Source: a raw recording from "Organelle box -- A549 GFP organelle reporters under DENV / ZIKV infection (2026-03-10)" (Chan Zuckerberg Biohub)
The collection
Live human lung adenocarcinoma A549 cells, each well carrying one GFP-tagged marker, were imaged in 3D every 6 h on a spinning-disk confocal in two uninfected wells, a Dengue-virus well and a Zika-virus well. Filming began a few hours after virus was added to the infected wells; the dose is not given.

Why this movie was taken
It is one of 29 uninfected fields with this marker, a baseline for comparison with the infected fields; no virus was added here. It was not chosen for what it shows and may be uneventful. Left: GFP-tagged G3BP1, listed as a stress granule marker, as a maximum projection that may not span the cells' whole depth (gamma 0.7; the brightest parts can saturate). Right: label-free phase reconstructed from brightfield, one plane. 0.353 µm per pixel; 4 frames, at 0, 6, 12 and 18 h after the first frame. Cells can move, divide or detach unseen between frames. Contrast is fixed across the set; no correction for bleaching, drift or focus was added. Fields of one well may overlap and are not independent replicates.

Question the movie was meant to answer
In uninfected cells, how is the G3BP1 signal distributed, and do it, cell shape or cell number change over 18 h?

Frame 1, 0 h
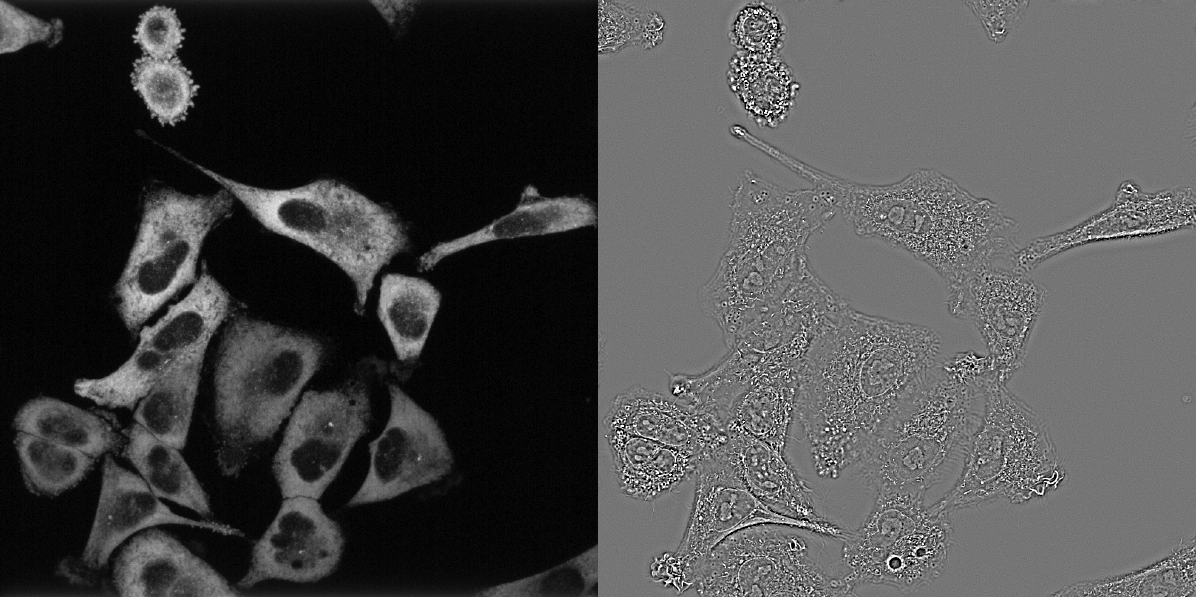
These A549 lung carcinoma cells carry GFP-tagged G3BP1, an RNA-binding protein that is normally dispersed through the cytoplasm. Other work shows that when stress blocks translation initiation, ribosomes run off and the exposed mRNA binds G3BP1, driving it to condense with RNA and other proteins into stress granules. Flaviviruses are reported to interfere with this response, so these virus-free cells show how G3BP1 and the culture behave over 18 h without infection.

At present most cells look unstressed: G3BP1 fills the cytoplasm, finely mottled, and is largely kept out of the nuclei. Dark gaps in the mottling are probably organelles or vesicles that exclude it. A few cells hold one or several small bright foci, often beside the nucleus; these could be minor G3BP1 assemblies, but they are too sparse to indicate a general stress response. Signal differs between neighbours, probably through unequal expression or cell thickness.

The cells form a loose, subconfluent patch, most of them flat and spread, some with long tails suggesting migration. Several nuclei are lobed, and one cell has a smaller second nuclear body, consistent with an aneuploid cancer line. Two touching round cells with knobbly surfaces could be daughters of a recent division or poorly attached, unhealthy cells; their brightness partly reflects their thickness.

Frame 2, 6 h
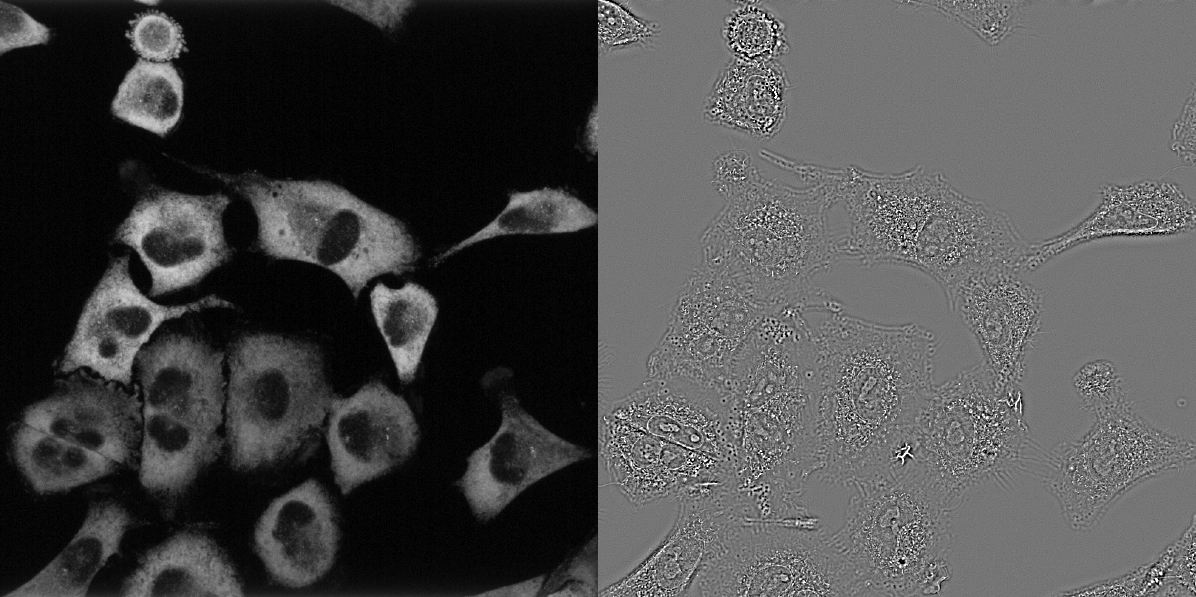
The cells spread and rearrange over these 6 h without mounting a general stress response: G3BP1 stays dispersed through the cytoplasm, with only sparse small foci, including some beside the nucleus of a cell in the lower patch.

Two neighbouring cells have probably become one. At 0 h this part of the patch held two cells, each with its own nucleus and a thin border between them; now a single broad cell there holds two nuclei, and G3BP1 runs unbroken between them. Every other cell present at 0 h still has a plausible counterpart, so the neighbours may have fused, or have been sisters whose separation failed. The join itself was not filmed, and one cell overlapping the other, or lost unseen, is not excluded. The brighter cell next to it keeps its small second nuclear body.

One of the two knobbly round cells has flattened into a smooth-edged, angular cell, so it was attaching and spreading rather than dying. Its partner remains round, and whether they are sisters is still unresolved. One cell has left the patch's outer side, and fine strands in phase between it and its former neighbour are probably retraction fibres from that migration. The long-tailed cell has shortened its tail and broadened. No mitotic figure is visible.

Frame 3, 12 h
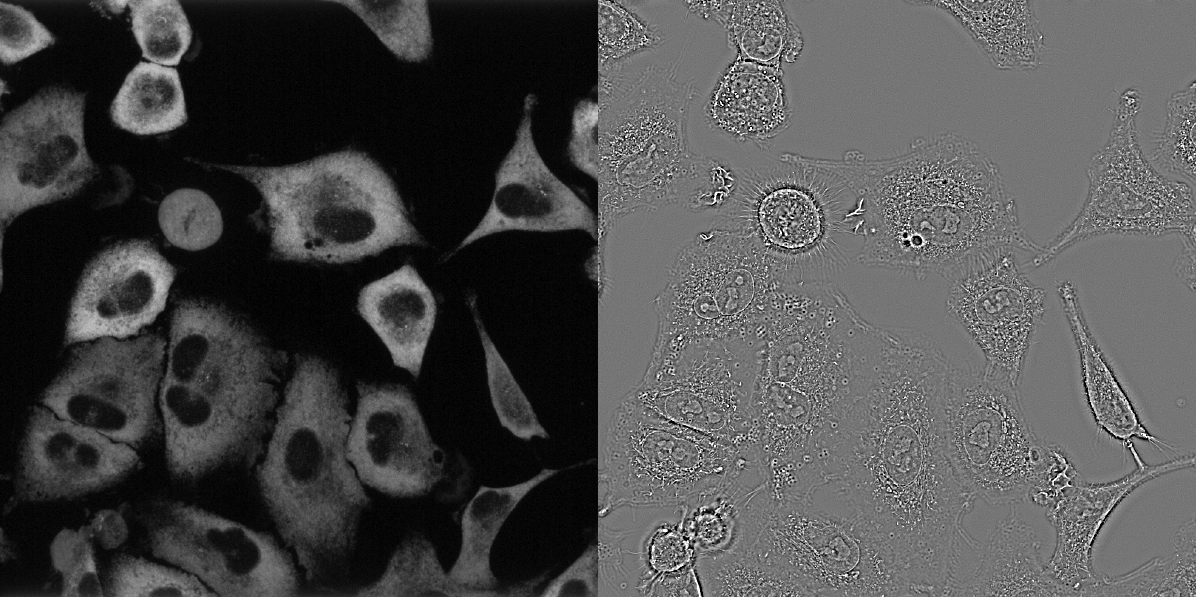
One cell has entered mitosis, so this uninfected culture is proliferating. It has rounded up to about 23 µm across while retraction fibres still anchor it to the substrate. G3BP1 fills it evenly, as expected once the nuclear envelope has broken down, and the dark bar across its middle, about 10 by 3 µm, is probably the metaphase plate, where packed chromosomes exclude the protein. From its position, it is probably the lobed-nucleus cell, though the 6 h gap leaves this uncertain.

Elsewhere G3BP1 stays dispersed, with a few tiny foci beside nuclei, so there is still no general stress response. The two-nucleus cell keeps both nuclei in one continuous cytoplasm as it spreads, favouring true binucleation over overlap. The remaining knobbly round cell has now smoothed and spread too, beside its partner.

A broad cell has moved in at the patch's outer edge. A slender cell now lies near the earlier migrant, but whether it arrived or came from an unseen division is unresolved. Two rounded bodies beside a lower cell are about 13 and 16 µm across, too large for ordinary blebs. They are probably small rounded cells, either just divided or detaching.

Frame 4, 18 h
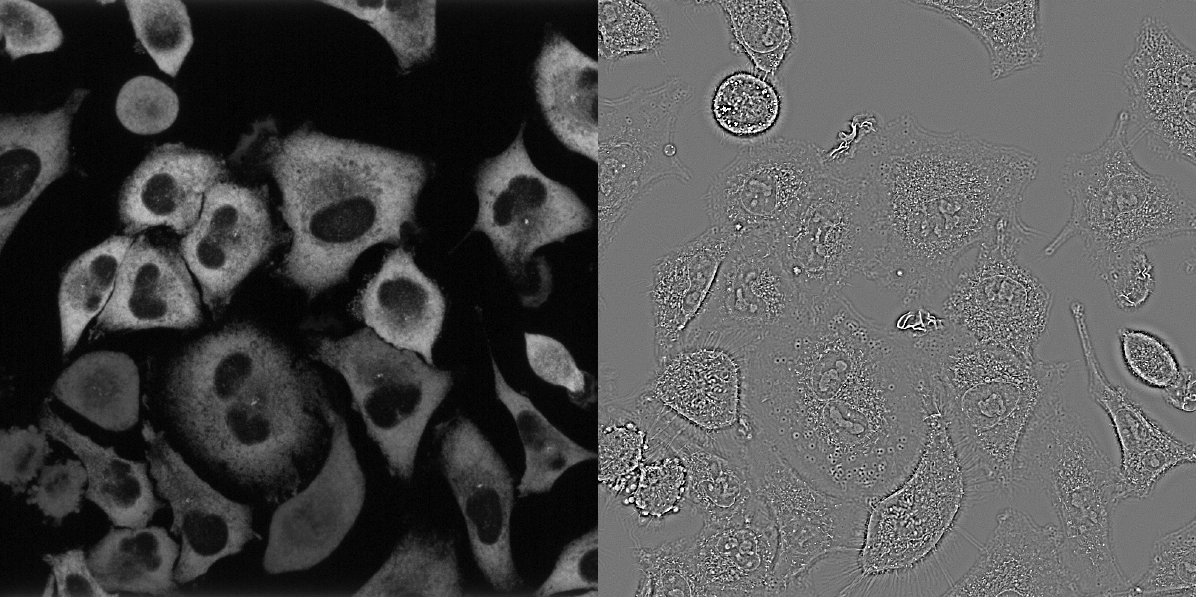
Cell number rises as the culture keeps dividing. At the patch's lower edge one division is caught in its last stages: two touching, blebbing cells each carry a dark bar that excludes G3BP1. The bars lie about 14 µm apart and run roughly across the line joining the cells, as expected of separated chromosome sets in late anaphase or telophase. The blebbing therefore probably belongs to cytokinesis rather than death; the parent is uncertain.

Where the metaphase cell and its bright neighbour lay, four similarly bright cells now sit in two adjoining pairs. The upper pair are probably the mitotic cell's daughters, with re-formed nuclei that again exclude G3BP1. The lower pair may come from an unseen division of the neighbour, but one still has a small second nuclear body and could be the neighbour itself.

More cells are probably entering mitosis. One of the formerly knobbly pair has rounded up with G3BP1 throughout. Two thicker cells in the lower patch, trailing retraction fibres, have lost the sharp nuclear gap and the fine mottling, and phase shows no clear nuclear outline or nucleoli; thickness could still mask nuclei. A bright, spindle-shaped cell newly seen at the outer edge also lacks a clear gap, but its state is unresolved.

The binucleate cell keeps both nuclei in one cytoplasm. Small foci persist beside several nuclei, including between its two, still without widespread stress granules.

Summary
G3BP1 is a cytoplasmic RNA-binding protein that, in other work, condenses with untranslated mRNA into stress granules when translation initiation stalls. In these uninfected A549 cells it stayed dispersed from 0 to 18 h and was largely kept out of interphase nuclei, with only sparse small foci. The culture was nonetheless active. Two knobbly round cells attached and spread, one by 6 h and the other by 12 h. Migrating cells shortened tails, left probable retraction fibres and rearranged the patch. Between 0 and 6 h two bordered neighbours were replaced by one cell with two nuclei, which it kept to 18 h. At 12 h one cell was rounded in probable metaphase: G3BP1 filled it except for a central bar, presumably chromosomes. By 18 h two adjoining pairs lay in that region; the upper pair are probably its daughters, with nuclei that exclude G3BP1 again. At 18 h two blebbing cells at the lower edge, each with a dark bar, were probably finishing another division, and three other cells without a clear nuclear gap were probably entering mitosis. No clear cell death was seen.

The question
The movie answers this partly. Distribution is the clearest part: all four frames show mostly cytoplasmic G3BP1, finely mottled in interphase cells, with few foci and no widespread granules, although brief episodes between frames would be missed. Granules would have been visible: in the two infected fields compared, several cells carry many bright ones by 18 h. The main redistribution is local, with G3BP1 filling the mitotic cells at 12 and 18 h and the cells without a nuclear gap at 18 h. Shape changes clearly throughout, through spreading, migration and rounding. Cell number rises from about 20 at 0 h to just under 30 at 18 h, counting cells cut by the edge and the dividing pair as two. Division contributes, but so do cells moving in, so no growth rate follows. Total G3BP1 per cell cannot be judged from a projection without bleaching correction.

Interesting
1. *Persistent perinuclear foci.* Small G3BP1 foci lie beside some nuclei, including between the paired nuclei at 18 h. They could be minor condensates, tag-driven aggregates or material gathered near the centrosome. Their presence is fairly certain, their identity unknown. Staining for TIA1, eIF3 and pericentrin, plus cycloheximide, which inhibits stress granules, would help separate these.

2. *Two neighbours become one two-nucleus cell.* A border separated two single-nucleus cells at 0 h; by 6 h one cytoplasm with two nuclei lay there, and it lasted to 18 h. Binucleation is likely. Fusion, or late failure of cytokinesis if they were sisters, would fit, but the join was not filmed and one cell could have left unseen. Membrane and DNA labels with imaging every few minutes would reveal the origin, and whether it divides again.

3. *A cluster of mitoses at 18 h.* The blebbing pair with dark bars is probably in late anaphase or telophase. Of the three cells probably entering mitosis, one is round, but two are still elongated or angular with retraction fibres. G3BP1 may reach the nuclear space before rounding is complete; their lost mottling and absent nuclear outlines in phase support this, though thickness could hide nuclei. A fourth, spindle-shaped cell at the edge is unresolved. Single z-planes, phospho-histone H3 and a lamin marker would test it.

